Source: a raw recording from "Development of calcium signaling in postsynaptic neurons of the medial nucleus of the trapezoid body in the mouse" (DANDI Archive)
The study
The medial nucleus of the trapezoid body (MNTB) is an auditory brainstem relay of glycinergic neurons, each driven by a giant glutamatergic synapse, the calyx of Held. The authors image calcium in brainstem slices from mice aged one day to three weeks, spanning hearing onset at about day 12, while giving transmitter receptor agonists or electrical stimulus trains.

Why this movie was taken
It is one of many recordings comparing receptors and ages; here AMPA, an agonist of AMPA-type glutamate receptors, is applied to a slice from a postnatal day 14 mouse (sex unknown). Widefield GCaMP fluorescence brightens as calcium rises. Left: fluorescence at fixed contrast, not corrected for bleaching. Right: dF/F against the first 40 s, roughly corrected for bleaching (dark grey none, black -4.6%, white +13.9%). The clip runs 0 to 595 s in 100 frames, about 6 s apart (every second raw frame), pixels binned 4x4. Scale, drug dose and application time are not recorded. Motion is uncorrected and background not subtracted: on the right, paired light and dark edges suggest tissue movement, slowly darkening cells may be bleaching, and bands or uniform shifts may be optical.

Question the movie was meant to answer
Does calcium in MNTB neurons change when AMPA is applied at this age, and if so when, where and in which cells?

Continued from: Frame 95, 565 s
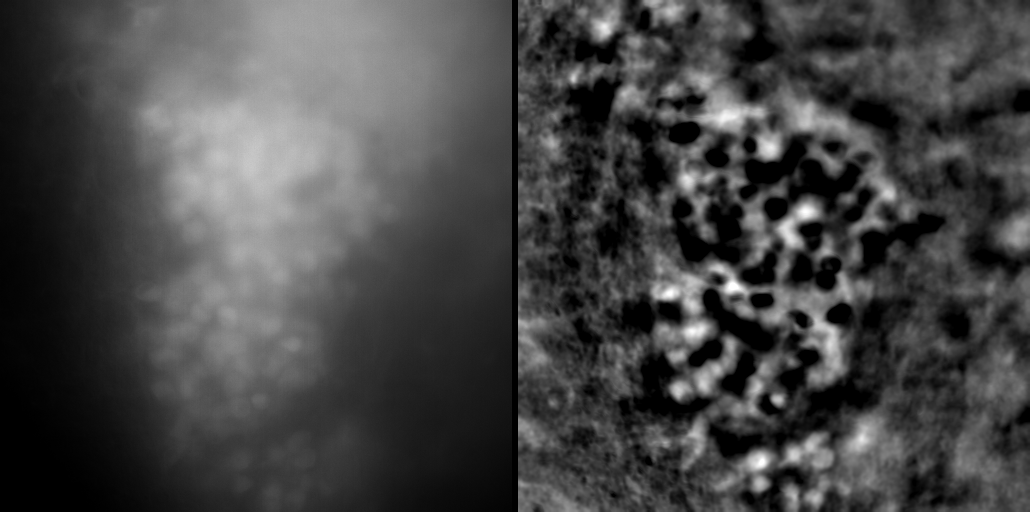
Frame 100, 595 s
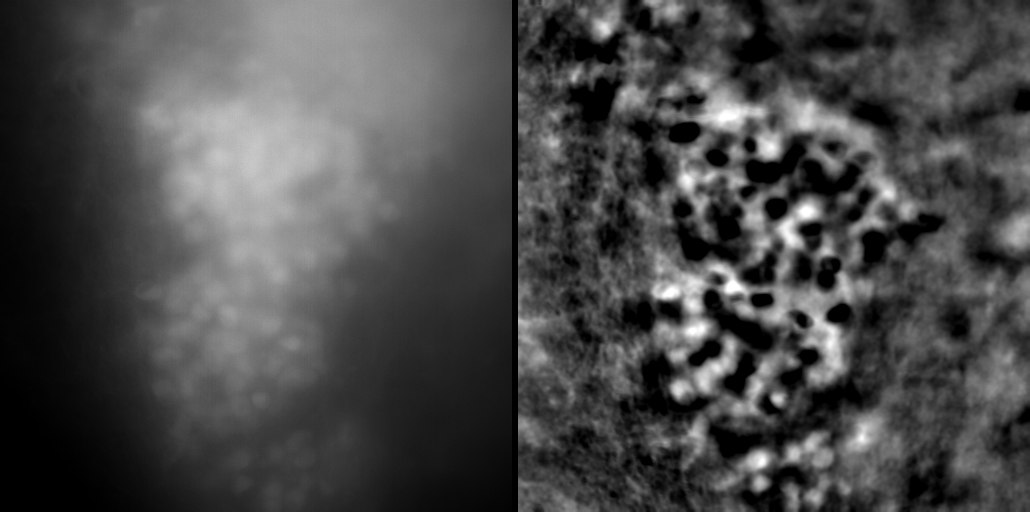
Single MNTB cells, not the population, change calcium at the end of the recording. A cell near the waist of the nucleus gains nearly 2% more over its surroundings between 565 and 595 s, becoming a bright disc; calcium is possible, but the cell may also be coming into focus. The cells that rose earlier continue to lose contrast. The tissue beyond both ends dims at 571 s and recovers by 577 s, another optical swing, while the gaps between somata finish marginally lighter.

Over the whole movie, the best candidate response to AMPA is the diffuse rise beside the nucleus that began at 156 s and peaked near 5% at 168 s. The nucleus changed by only 1 to 2%, more in the gaps than in the somata. Single cells rose later, from 409 s, at staggered times.

A large, shared rise of the in-focus somata is therefore unlikely in this P14 slice. Fast receptor gating, potassium conductances, buffering or uneven drug access could explain this, and progressive drift and defocus lowered the sensitivity throughout. Without a recorded application time or a blocker, neither the diffuse rise nor the late single-cell rises can be assigned to AMPA with certainty.

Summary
MNTB principal neurons receive glutamate from the calyx of Held and fire, releasing glycine onto their targets. Bath AMPA should open the same receptors directly. Calcium could then enter through voltage-gated channels and any GluA2-lacking receptors, while buffers, pumps and exchangers oppose it.

At 0 s a wedge of bright somata was at apparent rest. The slice drifted and the somata lost focus, fastest early but throughout the movie, leaving dark dF/F shapes that mark baseline positions. At 132 s the brightest soma flashed alone for one or two frames. From 156 s the tissue on one flank and beyond the broad end brightened, peaking about 5% up at 168 s and fading over the next 90 s; the nucleus changed by 1 to 2% and the opposite flank hardly at all. Straight-edged bands beyond both ends switched up and down throughout and are optical. From 409 s, single cell bodies rose by about 2 to 5% at staggered times.

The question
Calcium probably does change, but mainly beside the MNTB rather than in its in-focus somata. The diffuse rise begins between 150 and 156 s, when two other P14 slices in this dataset given AMPA begin to rise (about 140 to 160 s). Unlike the band swings, it appears in rows the bands do not reach, differs between the two flanks, and persists. In those other slices, somata and neuropil rise together by about 10%; here the somata gain about 1%, less than the gaps between them, so a principal-cell response is weak or hidden. Three cells in the narrower half of the nucleus start at about 409, 421 and 445 s, and one at the edge of the broad end at 469 s; their identity is not marked. Uneven drug access, fast-gating receptors (PMC6961283), defocus or the display floor may explain the weak nuclear response. Without an application time or a vehicle control, the link to AMPA remains probable, not proven.

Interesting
First, single cells load calcium one after another, beginning more than four minutes after the diffuse rise. Each takes about 20 to 30 s to peak; two fall back within about two minutes, one halves within a minute, and one stays raised to the end. Delayed calcium loading in depolarized or stressed neurons is possible, as is spontaneous activity (fairly confident in calcium, low confidence in cause). Repeating with an AMPA receptor blocker, a vehicle control and a viability dye would separate them.

Second, the brightest soma's transient at 132 s precedes the diffuse rise and recovers within about 12 s. It is probably spontaneous calcium entry (moderate confidence), since the slice did not jump. Blocking sodium channels and calcium channels before drug application, with faster imaging, would test its source. Its lasting light dF/F patch instead grows with the drift, while the raw soma fades into its surroundings.

Third, small rounded cells beyond the narrow end gain contrast gradually from the first minutes, while somata in the broad half lose about 40% of their local contrast. The focal plane is therefore probably changing through tissue; mechanical settling is simpler than AMPA-driven swelling because drift began at once (low confidence in swelling). Volumetric imaging of a calcium-insensitive marker during vehicle and AMPA would distinguish them, and cell-type markers would show whether these cells belong to the MNTB.

